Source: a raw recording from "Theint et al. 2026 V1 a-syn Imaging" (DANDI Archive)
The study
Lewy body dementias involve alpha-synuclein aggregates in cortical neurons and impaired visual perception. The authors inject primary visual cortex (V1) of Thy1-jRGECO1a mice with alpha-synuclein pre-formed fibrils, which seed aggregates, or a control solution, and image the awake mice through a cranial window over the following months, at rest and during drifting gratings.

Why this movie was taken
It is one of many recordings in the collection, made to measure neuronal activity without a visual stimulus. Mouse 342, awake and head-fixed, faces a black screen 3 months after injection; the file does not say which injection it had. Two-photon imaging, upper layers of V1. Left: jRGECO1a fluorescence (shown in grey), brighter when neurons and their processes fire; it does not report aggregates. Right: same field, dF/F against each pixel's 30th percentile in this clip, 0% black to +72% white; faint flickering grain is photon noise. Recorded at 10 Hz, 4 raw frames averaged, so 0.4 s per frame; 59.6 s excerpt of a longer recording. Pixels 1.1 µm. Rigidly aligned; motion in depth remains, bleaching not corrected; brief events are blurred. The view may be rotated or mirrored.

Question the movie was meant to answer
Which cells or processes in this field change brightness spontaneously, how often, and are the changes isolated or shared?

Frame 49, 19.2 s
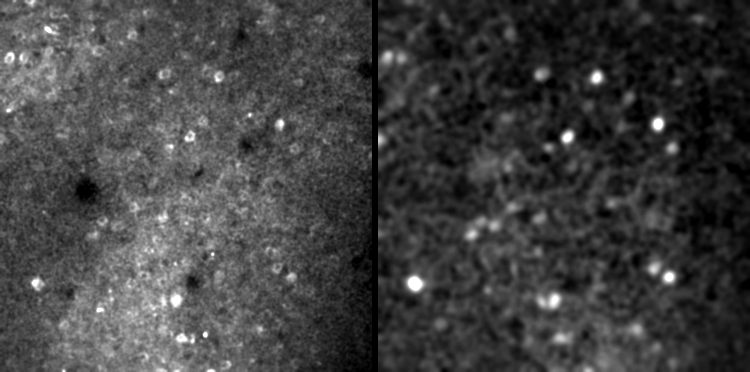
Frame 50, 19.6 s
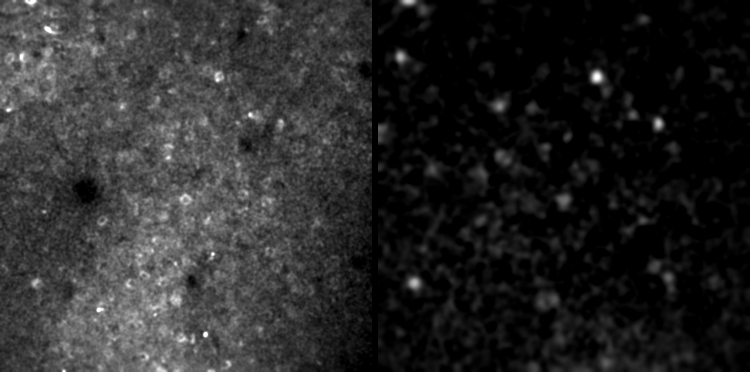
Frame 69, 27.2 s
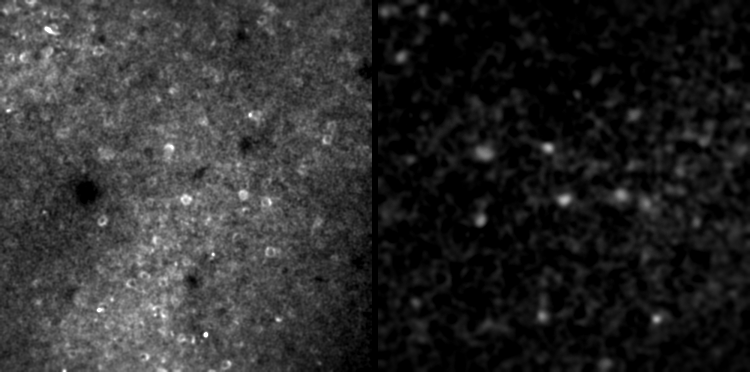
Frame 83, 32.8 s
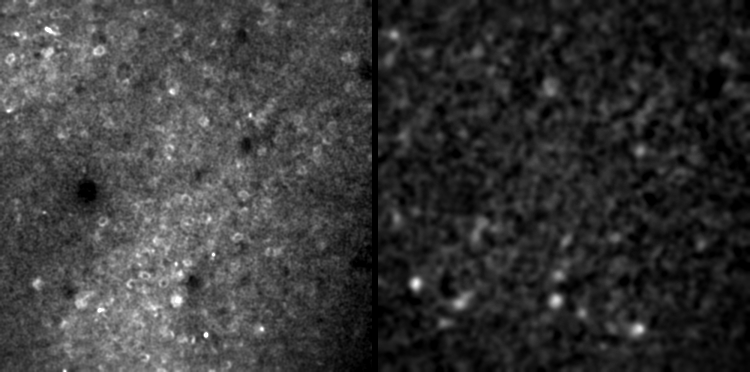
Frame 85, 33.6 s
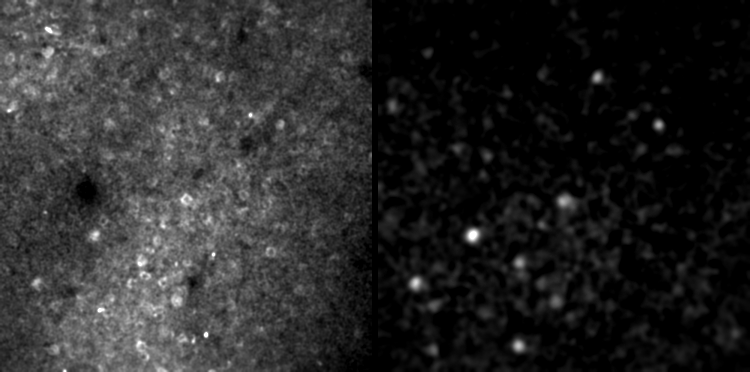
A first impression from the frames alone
The same constellation of cells reappears about 14 s apart. Seen: the spots at 19.6 s in the upper centre, to its lower right, in mid-field and far left below the large vessel recur at matching positions at 33.6 s. The soma below the lower vessel also rises in both episodes (19.2 and 32.8 s). The notes link only the last two cells. The fluorescence panels at 19.6 and 33.6 s also look alike, including the central ring. Inference: either a co-active ensemble fired twice, or the tissue returned to the same depth and exposed the same cells. The second is strongly favoured for the dim members, but some cells are far brighter at 19.2 s than at 33.6 s, which a return of depth alone would not readily explain. This could be both a tool for sorting plane effects from firing and a candidate repeating ensemble.

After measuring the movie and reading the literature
Five brain cells fire together twice
In a resting mouse, five of the 33 visual-cortex cells that lit up in two bursts about 14 seconds apart took part in both, and the same five also tended to brighten together in one other recording, which looks like loosely grouped firing, although a small focus shift was not ruled out by a clean depth test.

At rest this field shows sparse firing broken by moments when many cells light at once. The largest is at 19.2 s (frame 49), with 16 active spots against a chance limit of 10. A more spread-out event runs from 32.8 to 33.6 s. The reader saw one constellation in both.

Measured cell by cell, this is half right. Of 33 spots active in either event, five scattered somata fire in both; 1.7 would be expected from how busy cells and frames are (p=0.01), and the result holds across detection thresholds. The other 28 fire in one event only, including bright cells of the first that are silent in the second. The soma below the lower vessel is often active and the mid-field ring is not a clean member. "A shared core" is the fair wording. Over the whole clip, an overlap of five somewhere is not exceptional.

Depth could not be tested cleanly. A speck-based focus index proved to follow global brightness (r=-0.80), and background structure at frames 49 and 84 is somewhat alike. Still, a change of depth fits the five poorly: their signals rise fast and mostly fade over two to four frames, pixels brighten by hundreds while almost none dim, and index-matched frames lack the core. Dim spots remain open.

The strongest evidence comes from another recording of the same field, with gratings. The five, chosen only from rest, are correlated there: mean r 0.22, matched fives near zero, p=0.0004, whichever cell is left out. It survives neuropil subtraction and population-mean regression, and a weaker correlation exists at rest outside the events. The grating response repeats every 32 s, as eight directions at 4 s would give (inference), and both the repeated part and the remainder are shared.

Three results narrow this. Against cells that joined only the first event, the five are just marginally more correlated (p about 0.04). Removing three principal components abolishes the correlation. And no more than three of the five pass threshold together in the gratings clip. So this is a loose group, possibly part of a broad state-driven mode. Cause (tuning, wiring, arousal) is untested. Averaging to 0.4 s means "together" is within about a second.

Recurring co-active groups at rest and during gratings are established in awake mouse V1 (PMC8376248). The source preprint could not be read. This is an ordinary example of a known phenomenon, in one mouse; nothing links it to alpha-synuclein.

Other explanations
1. Shared arousal or movement drive with no specific group: about 15% as sufficient; also a likely contributor.
For: tissue brightens 11% at frame 49 and 3-7% at 83-84 while the vessel lumen barely does (relative slope 0.13 vs 1.09); first-episode participants as a whole are mildly correlated in gratings (18 cells, r=0.084); three-component removal abolishes the core correlation.
Against: survives population-mean regression.

2. Tissue returned to the same depth (reader's favoured reading for the dim members): about 8% for the five; open for dim spots.
For: with active spots masked, residual structure at 49 and 84 is alike (r=0.084, 99.9th percentile), though 49-85 (74.5th) and 50-84 (80th) are not; speck index low at 49, 83, 84 (-2.0, -2.3, -1.7 robust SD); 7.7% of spots follow that index against at most 3.6% after shifting it.
Against: decay shape, one-sided change, cells bright in one episode only, correlation in another recording.

3. Chance overlap of busy cells: about 5%.
For: clip-wide maximum within null.
Against: p=0.01 at the stated frames, threshold robustness, held-out correlation.

4. Processing: about 2%. Averaging 4 raw frames (0.4 s) blurs order and can make staggered firing look simultaneous, so "together" means within 0.4-1.2 s. The 30th-percentile dF/F hides often-active cells (the missed soma). Excerpting 60 s of 300 s limits how unusual two events can be called. None of these creates the same five positions in both episodes. Frame shifts 0.2 px or less; few saturated pixels; the episodes hold different cells, so no frame duplication.

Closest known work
Nearest: PMC8376248 (opened), Long-term stability of cortical ensembles. Same: awake mouse V1 layer 2/3, co-active groups at rest and with gratings, circular-shift nulls, many groups stable over weeks (54% of spontaneous, 72% of evoked on day 1). Differs: GCaMP6, formal clustering, longer sessions, no injection. What is left as new here: nothing in kind; only one more example, with jRGECO1a and five cells.
PMC8643497 (opened): striatal fibrils, awake two-photon in somatosensory cortex; pairwise correlations raised during whisking, unchanged when stationary. Differs: area, seeding route, group comparison; passages read do not test recurrence of a set.
PMC6181368 (opened): Thy1-jRGECO1a in V1, half-decay 110-180 ms under anaesthesia; fits fast transients, while our 2-4 frame tails would need bursts or longer firing.
PMC11015011 (abstract only): V1 ensembles under visual stimulation.
Miller et al. 2014 is cited within PMC8376248; searched for, not found or opened.

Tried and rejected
- Full-pattern replay: rejected, 28 of 33 differ.
- Fixed 14 s rhythm: pattern autocorrelation at 34-36 frames -0.015; the same measure finds the 80-frame repeat in gratings (0.17).
- General excess recurrence in the main clip: weak (bin pairs sharing at least 3 cells 13 vs 95% null 9; recurring pairs 76 vs 73; maximum 5 vs 5).
- Third recurrence at frame 125: only partial, core mean 0.27, from (280,124) and (37,283) with (17,218) and (261,328).
- Speck brightness as a depth index: rejected as a clean test, since it follows global brightness (r=-0.80).
- Masked-structure similarity as a depth test: ambiguous, undetected activity contributes.
- Five recurrent cells as a sharply distinct ensemble: only marginal against their own first-episode co-participants (p about 0.04).
- rec_16235960: a different field by eye; not used for matching.

